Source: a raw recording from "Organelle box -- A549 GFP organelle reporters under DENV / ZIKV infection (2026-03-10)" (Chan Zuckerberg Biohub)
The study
Live A549 human lung adenocarcinoma cells, each well carrying one GFP-tagged organelle marker, were imaged in 3D every 6 h on a spinning-disk confocal, either uninfected (two replicate wells) or infected with Dengue or Zika virus. The collection allows a marker to be compared across these conditions.

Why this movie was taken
It is one field of an uninfected control well (B5), one of 29 control fields for this marker; fields of one well may overlap and are not independent replicates. Left: GFP-tagged G3BP1, a marker for stress granules, as a maximum projection that may not span the full cell depth, shown at gamma 0.7 with fixed contrast; the brightest parts can saturate. Right: label-free phase of the same field, one plane, reconstructed from brightfield. 0.353 µm per pixel. Only 4 frames, at 0, 6, 12 and 18 h after the first; cells can move, divide or detach unseen between them. No virus was added here; in infected wells filming began a few hours after virus addition, dose not given. No correction for bleaching, drift or focus was added. The field was not chosen for what it shows and may be uneventful.

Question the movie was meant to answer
Without virus, how are the G3BP1 signal and the number, shape and arrangement of cells at each time point, and does any of this change over 18 h?

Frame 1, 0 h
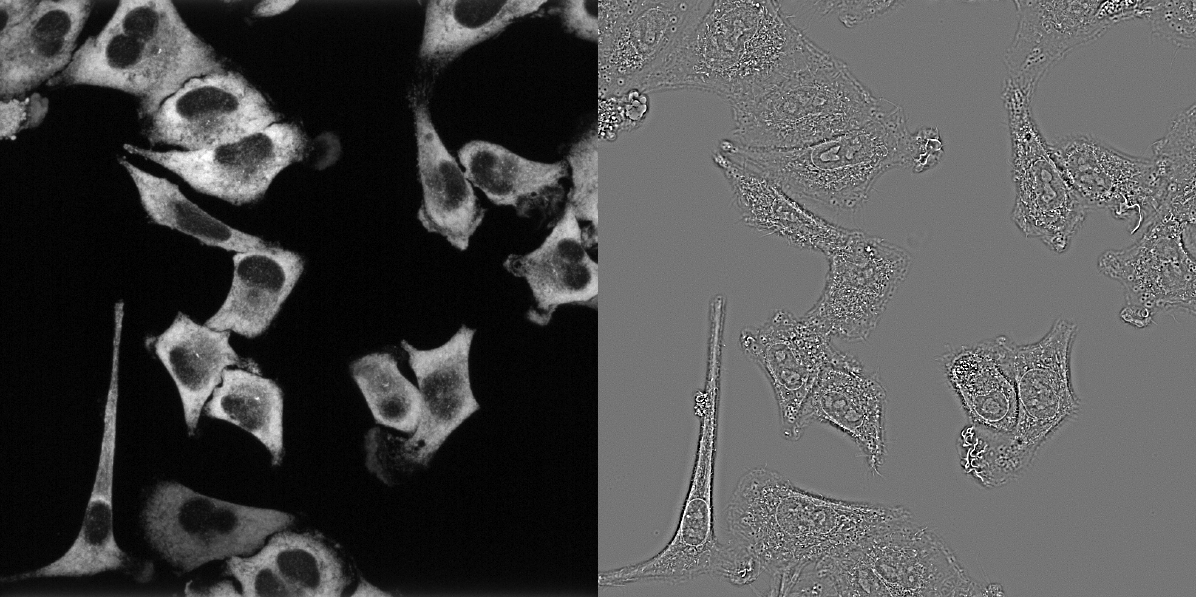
These A549 lung carcinoma cells carry GFP-tagged G3BP1, an RNA-binding protein that normally stays dispersed in the cytoplasm. In other work, stress that stalls translation initiation strips ribosomes from mRNAs, and G3BP1 binds the exposed RNA and condenses with it into stress granules. Dengue and Zika can engage or suppress this response, so this virus-free well shows how much G3BP1 reorganises through culture and imaging alone.

At the start the cells look largely unstressed by this marker: G3BP1 fills the cytoplasm diffusely, out to the tips of the protrusions, and is much weaker in the nuclei. No cell holds the many large, bright cytoplasmic granules of a full stress response. A few cells have tiny bright specks near the nucleus, one of them short and rod-like; these could be small G3BP1 assemblies or something else, such as a centrosome-associated pool. G3BP1 level differs between cells, with one flattened cell at only about half the field's typical signal, probably from unequal expression or thickness.

A little over twenty cells, some cut by the field edge, form loose chains and small clusters and cover about a third of the substrate. Most are spread and polygonal or spindle-shaped, and one extends a very long, thin process. Several cells push out thin, G3BP1-poor sheets whose folded edges look rough in phase, as ruffling lamellae do. One cell cut by the left edge is blebbed and may be dying.

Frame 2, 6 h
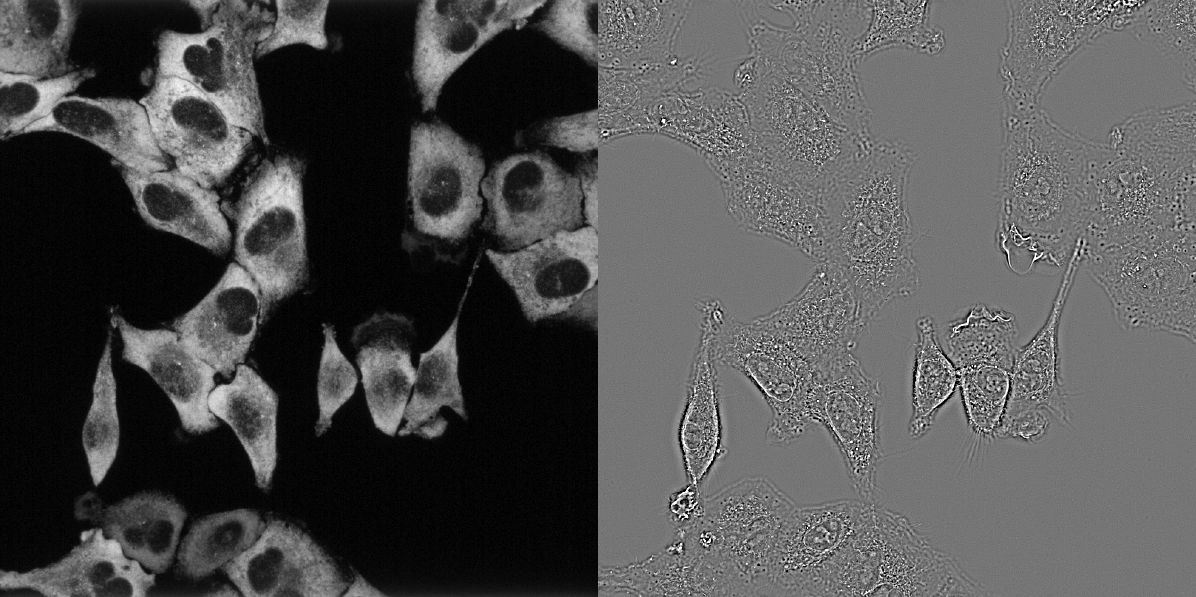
The cells have moved and regrouped without building a stress-granule response. G3BP1 remains diffuse in the cytoplasm and low in nuclei, so neither imaging nor 6 h of culture has visibly condensed it. Tiny specks persist beside a few nuclei; in one cell the speck sits in a dimmer zone facing the nuclear indentation, which fits a centrosome-associated pool better than a stress granule but does not prove it.

The cell with the long process is now a compact spindle. Its tip is nearly where it was while its nucleus lies roughly 30 µm closer to that tip, so the body probably advanced along the process as the rear retracted. Elsewhere, cells have closed gaps, forming a more continuous chain.

Two smaller dim cells occupy the place of the single dim one. Their shared low G3BP1 level suggests daughters, but one has a lobed nucleus much like the original cell's, so it could be that cell with a dim newcomer beside it. A former pair is now a trio, by division or arrival; neither mitosis was seen.

Thin, G3BP1-poor ruffled sheets project from several living cells, showing active protrusion at their edges.

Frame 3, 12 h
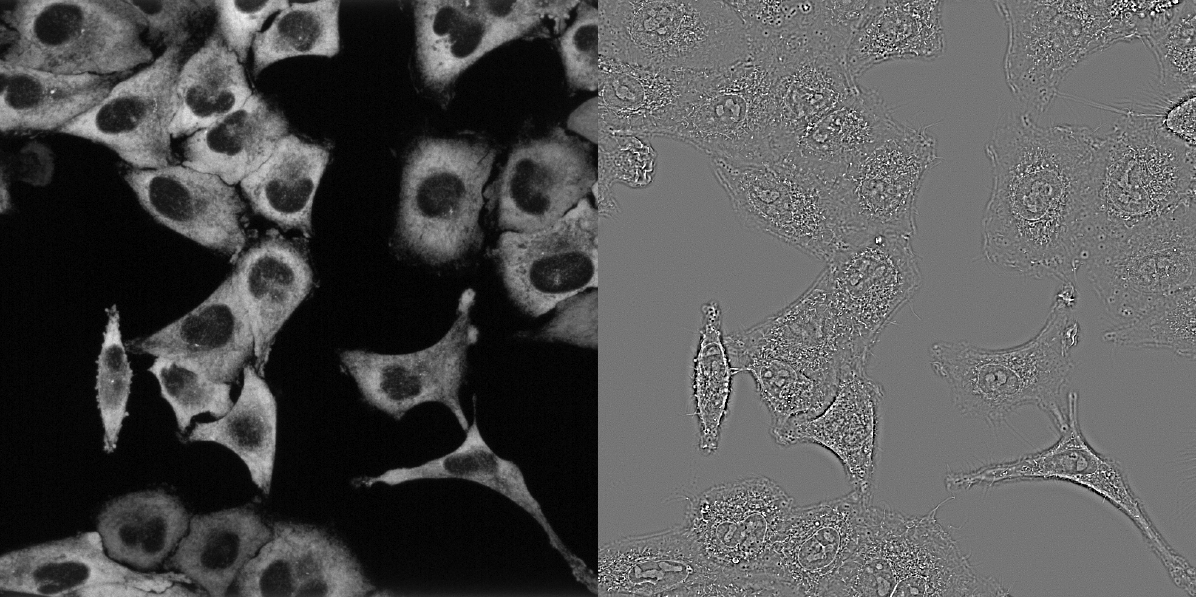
The cells keep migrating, packing together and probably dividing, and G3BP1 still has not condensed: it stays diffuse in the cytoplasm and low in interphase nuclei, so 12 h of culture and imaging has not triggered visible stress granules. Single specks or a short row remain beside several nuclei, some near the indentation, which again suggests a centrosome-associated pool.

At the right edge, where a spread cell lay before, a cell has drawn up into a thick, rounded body on fine retraction fibres. Its visible part has even G3BP1 with no dark nucleus, as in whole rounded mitotic cells in another field of this well, so it is probably in mitosis; the field edge hides the rest.

The chain has gained cells. Where one cell lay in its middle, two now sit with nuclear indentations facing away from each other, as expected of daughters whose centrosomes lie at opposite former spindle poles; arrival is also possible. The low-G3BP1 pair stays together and similarly dim.

The trio has become two cells, one spread and one with three long processes; the third has probably moved away. The spindle is shorter and narrower with a spiky margin, probably retracting, though its nucleus looks intact and has moved further toward the old tip. A thin thread ties it to the chain. The upper-right cell that had ruffles has lost them and spread, so those ruffles were transient.

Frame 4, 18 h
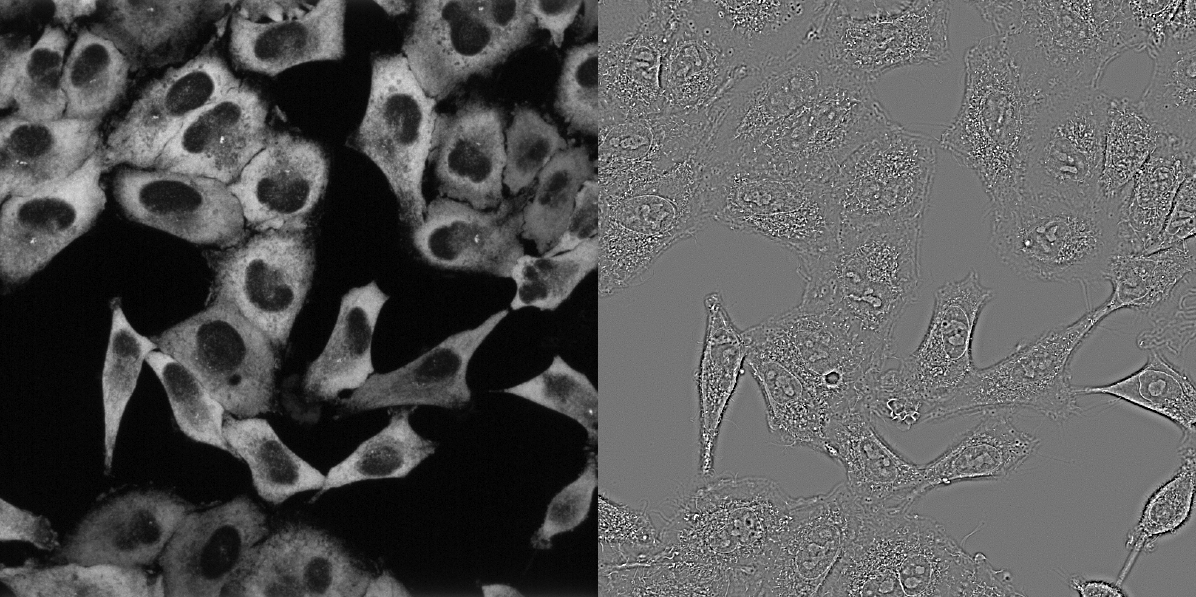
Through 18 h these virus-free cells keep G3BP1 diffuse in the cytoplasm and low in nuclei; none builds a field of large granules, so culture and imaging trigger no visible stress-granule response. Small perinuclear clusters are conspicuous in several cells, some in the dimmer zone by the nuclear indentation, but bright spots have not become denser per area of cell since 0 h. That still fits a centrosome-associated pool, though small G3BP1 assemblies remain possible.

The field now holds nearly forty cells, including partial ones, against a little over twenty at the start, and cells cover about half the substrate instead of a third. Where the rounded cell stood at the right edge, two small cells with similar, moderate G3BP1 now lie side by side, probably its daughters. Immigration could also add cells. Slender cells link tip to tip below the chain. I cannot trace the three-process cell with confidence.

The spiky spindle cell has smoothed and widened, and its thread-like link to the chain is now a broader contact, so its earlier retraction was reversible rather than a step towards death. One chain cell has a new round, G3BP1-excluding body beside its nucleus, probably a vacuole or engulfed material. A rough, very dim clump nearby may be a cell remnant or ruffles.

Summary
G3BP1 is an RNA-binding protein. In other work, it condenses untranslated mRNAs into stress granules when stress represses translation initiation (PMC10830107). In this virus-free well, G3BP1 remains diffuse in the cytoplasm and low in interphase nuclei at 0, 6, 12 and 18 h. Only tiny perinuclear specks appear, at every time point, so no visible stress-granule response develops.

Meanwhile the A549 cells behave as a motile, growing population. A little over twenty cells in loose chains at 0 h become nearly forty by 18 h, with fuller clusters and slender cells linked tip to tip. By 6 h the cell with a very long process has become a compact spindle, probably by moving along that process. It is narrow and spiky at 12 h, then smooth and in broader contact with a neighbour at 18 h. At 12 h a cell at the right edge has rounded up, probably in mitosis, and at 18 h two small cells lie in its place. One low-G3BP1 cell is replaced by two dim cells by 6 h, possibly daughters. Ruffles come and go.

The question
The movie largely answers it. All four frames show diffuse cytoplasmic G3BP1 without large granules, so the absence of a visible stress-granule response is clear at those times. In one Dengue and one Zika field of the same marker, many cells hold bright granules by 18 h; two further control fields do not. Granules that formed and dissolved between frames, or lay outside the projection, would be missed. Bright spots do not become denser per area of cell, though their identity is unresolved. Cells cover about 30, 38, 43 and 53% of the field, so total G3BP1 signal rises by about half. The median signal within cells falls by nearly a fifth, with smaller falls in the two other control fields; spreading, bleaching or focus could cause this. Cell number rises steadily, roughly 23, 28, 32 and 40 by eye, partial cells included. Cells change between spread, spindle and branched shapes, and chains and clusters fill in. Apart from one probable division at the field edge, division, arrival and loss cannot be separated at 6 h intervals.

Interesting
1. Perinuclear specks often sit in the dimmer zone by the nuclear indentation and are present from the start, also in other control fields. They could be a centrosome-associated pool or small G3BP1 condensates; I favour the first with low-to-moderate confidence. Centrosome co-staining, a second stress-granule marker such as TIA1 and cycloheximide, a stress-granule inhibitor in other work (PMC10824102), would help separate them.

2. The dim pair keeps a low G3BP1 level from 6 to 18 h, about two-thirds of the field's typical signal, suggesting inherited reporter expression. Their kinship is uncertain, because one keeps a lobed nucleus like the original cell's, and flatness also lowers signal. Frequent imaging through mitosis with a volume marker would test this; arsenite could then show whether reporter level affects granule formation.

3. The spindle cell narrows with a spiky margin at 12 h and recovers by 18 h, so such retraction need not mean death. Its identity is fairly secure from its position; the cause is unknown, perhaps weakened adhesion or raised contractility. Imaging every few minutes with adhesion and caspase reporters, with and without myosin inhibition, would test this.

